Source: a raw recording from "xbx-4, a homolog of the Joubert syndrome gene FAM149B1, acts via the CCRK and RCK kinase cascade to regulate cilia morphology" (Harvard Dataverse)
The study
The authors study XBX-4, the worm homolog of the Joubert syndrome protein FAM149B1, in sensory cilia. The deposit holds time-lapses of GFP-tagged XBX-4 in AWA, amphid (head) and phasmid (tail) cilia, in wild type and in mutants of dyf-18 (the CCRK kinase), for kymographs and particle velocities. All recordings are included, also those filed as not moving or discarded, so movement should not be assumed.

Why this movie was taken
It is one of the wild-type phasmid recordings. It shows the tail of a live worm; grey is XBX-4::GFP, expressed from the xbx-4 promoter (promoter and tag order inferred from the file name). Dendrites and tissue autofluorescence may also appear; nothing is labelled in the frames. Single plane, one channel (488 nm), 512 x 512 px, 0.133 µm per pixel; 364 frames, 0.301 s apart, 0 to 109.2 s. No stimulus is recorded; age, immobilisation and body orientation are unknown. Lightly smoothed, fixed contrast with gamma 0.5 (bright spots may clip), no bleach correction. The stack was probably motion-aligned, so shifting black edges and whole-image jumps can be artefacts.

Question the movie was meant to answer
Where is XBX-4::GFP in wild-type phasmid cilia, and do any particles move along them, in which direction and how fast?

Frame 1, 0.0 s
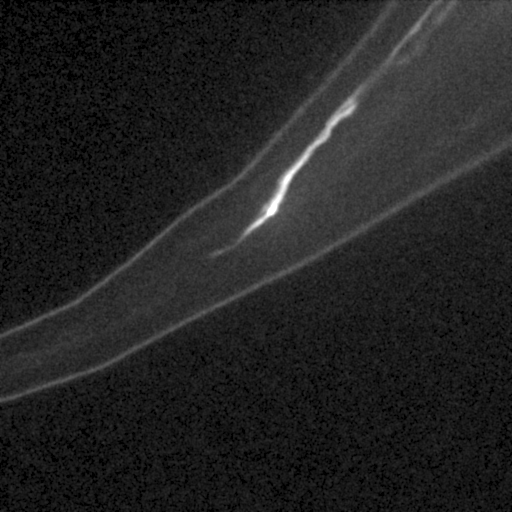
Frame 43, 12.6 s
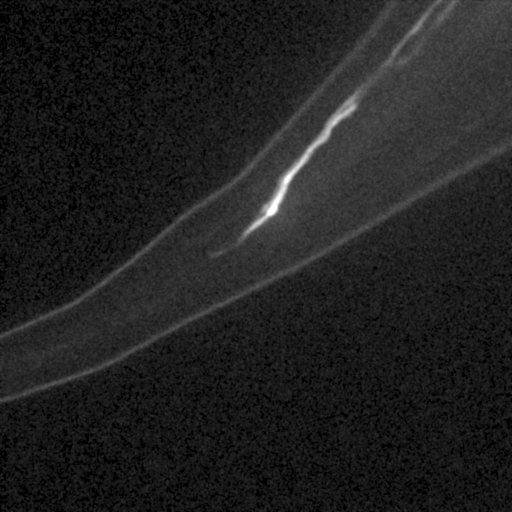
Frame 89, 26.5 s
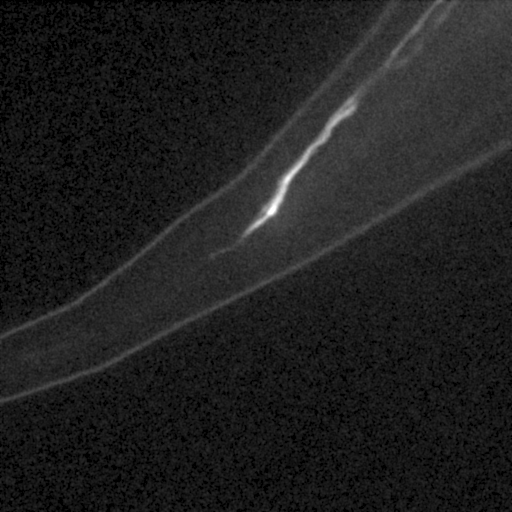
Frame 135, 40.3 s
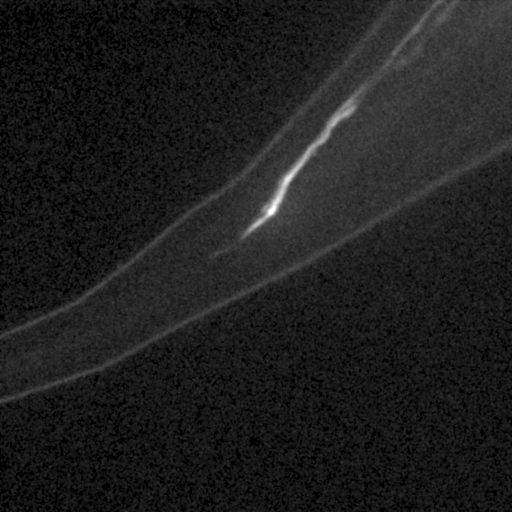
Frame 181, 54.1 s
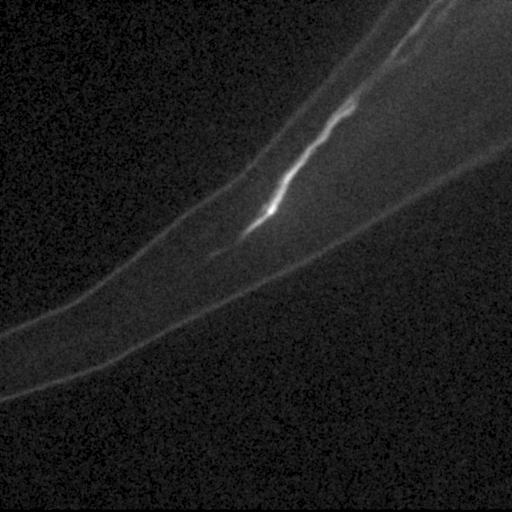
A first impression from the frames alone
XBX-4 has a sharp, stationary anterior boundary too far forward to be the base of a normal-length cilium ending at the distal tip. Seen: XBX-4 drops abruptly from the bright stretch to faint strands at the fork, and the edge neither moves nor visibly blurs in 109 s. From the fork to the end of the distal strand is about 28 µm at the stated scale. Known: phasmid cilia are about 8 µm long, and free soluble protein should smooth a step unless a barrier, binding or a change in process volume maintains it. The tail is about 14 µm wide by eye at the knot, which argues against a gross scale error. Inference: XBX-4 may be retained in a long distal-dendrite domain ahead of the ciliary base, an unexpected compartment for a cilia protein. A wider process, overlap of PHA and PHB, or a dendrite leaving the focal plane could also give the step.

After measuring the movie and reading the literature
XBX-4 edge lies in dendrite, cause open
In one worm's tail the bright XBX-4 signal ends abruptly about 17 µm ahead of the cilium base, within the nerve-cell dendrite, but the recording cannot tell whether the protein is held there or the dendrites simply part, thin or leave focus, and similar sharp dips occur at other places in other worms.

What would settle the cause of this edge, a z-stack with a volume marker, is missing. What follows separates position, which the movies show well, from mechanism, which they do not.

Phasmid neurons send dendrites back into the tail, each ending in a rod-like cilium. The first reader saw XBX-4::GFP end abruptly at a fork and argued that the fork is too far forward to be a ciliary base. The edge is real. Signal falls 2.8-fold over 1.3 µm and 5.9-fold over 4 µm, keeps its place within about 0.2 µm for 109 s, and appears in 28 of 28 single frames sampled, so averaging did not make it. Clipping did not either.

The base is most likely the knot. Knot to tip is 6.9-10.0 µm in 4 of 4 wild types, near the published 7 µm. Tipward motion beyond the knot exceeds its shuffled limit in 5 of 5 traced movies and stands highest there in each. It is not exclusive: weaker signals of both directions exceed their limits in dendrite, notably bodyward motion at 7-13 µm in this movie. The bright stretch is therefore distal dendrite, by inference, since no base marker was imaged.

Why the signal stops is open. The strand ahead of the fork is broad, then narrow again. I first took this for loss of focus, but two sharp strands about 0.6 µm apart fit as well or better over most of it. Strands parting, thinning or tilting remain the favoured family of causes, about 70% together. A remainder speaks against them: strands that look sharp further forward are still 3-4 times dimmer than the bundle.

Sharp drops are not special to this worm. A fall of at least 2.4-fold within 1.3 µm occurs ahead of the knot in 5 of 6 movies, at places from about 4 to 23 µm; some may come from paths that leave a branch. In three movies signal recovers beyond such a drop. In wt_220 a late fade occurs without any broadening, which counts against focus and leaves room for a graded loss of protein. An edge at about 17 µm without full recovery is found only here, so a fixed molecular boundary is not supported, though not excluded.

The source paper could not be opened. The nearest papers read describe phasmid cilium layout and another protein in distal dendrites. What is left is a modest description: dendritic XBX-4::GFP is strong and uneven in the four wild-type worms examined, with one fixed edge of unknown cause.

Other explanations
1. Strands separating or dendrite thinning (about 40% as main cause). For: prongs, the two-strand fit, beaded dendrites in dyf-18_152. Against: splitting of two equal strands alone gives at most a factor of two each, and summing them should restore the signal; thinning is unmeasured.

2. Leaving the focal plane (about 30% as main cause). For: a single broad profile fits slightly better at 22.25-23.75 µm; in wt_231 the dendrite falls 7.9-fold over 4 µm, then brightens again at 22.7 µm. Against: the width has the two-strand reading; wt_220 fades with no broadening.

3. Real XBX-4 retention with an anterior limit (about 15%). For: the 3-4-fold remainder; wt_220 declines from 1.89 at 23.4 µm to 0.31 at 29.8 µm at constant width. Against: that fade is gradual and further forward; signal returns beyond drops in wt_231, wt_220 and dyf-18_152.

4. Patchy XBX-4 or varicosities ending at the fork (about 10%). For: sharp drops in 5 of 6 movies. Against: no full recovery within the main field.

5. Fork is the base of very long cilia (under 3%). Against: the distances and motion above.

6. Saturation, drift, averaging or stitching (under 2%). Against: 28 of 28 single frames, fixed position, no late clipping.

7. Gross scale error (about 5%). Cuticle-ridge period gave 1.36 and 1.18 µm by two measures in dyf-18_152, plausible but uncalibrated.

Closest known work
Nearest opened for the anatomy: PMC9300729 (passages), OCR-2 in phasmid cilia. It gives about 7 µm cilia, a periciliary compartment ahead of the transition zone, and directed motion in the dendrite. Same: cilia type, length and layout. Differs: membrane channel; no step about 17 µm up the dendrite in the passages read.

Nearest opened for protein in the dendrite: PMC11917482 (passages), GFP::DLK-1 raised in cilia stumps and distal dendrites of IFT mutants. Differs: mutant, amphid, no phasmid edge.

Others opened in passages:
- PMC12632803: phasmid dendrites and cilia in septin mutants; not XBX-4.
- PMC13126320: xbx-4 expression in amphid and phasmid neurons, and behaviour.
- PMC9391949: DYF-18, DYF-5 and CDKL-1 genetics; no XBX-4 localization found.

PMC8692433 could not be opened.

Left as new: a description, in one animal, of a fixed edge in dendritic XBX-4::GFP. Its mechanism is not established.

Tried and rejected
- My first version said the sharp step was absent from all other movies and was mostly a focus artefact. A uniform drop measure and a two-strand fit did not support either statement; both are withdrawn.
- A first motion score was dominated by whole-process flicker. It was replaced by local spatial high-pass and cross-correlation with shuffles and injected particles. The shuffle may understate correlated noise, so values just above the limit are not claimed.
- Injected 5% particles at the fork were recovered (0.124), but 2% particles were not distinguishable (0.027; limit 0.026), so dim traffic there would be missed.
- The motion test used only continuous intervals in wt_231, wt_220 and dyf-18_152; dyf-18_156 was not tested for motion.
- The rest-of-movie average of wt_231 includes a moving black border at its anterior end; frames 1-60 were used for the fold falls.

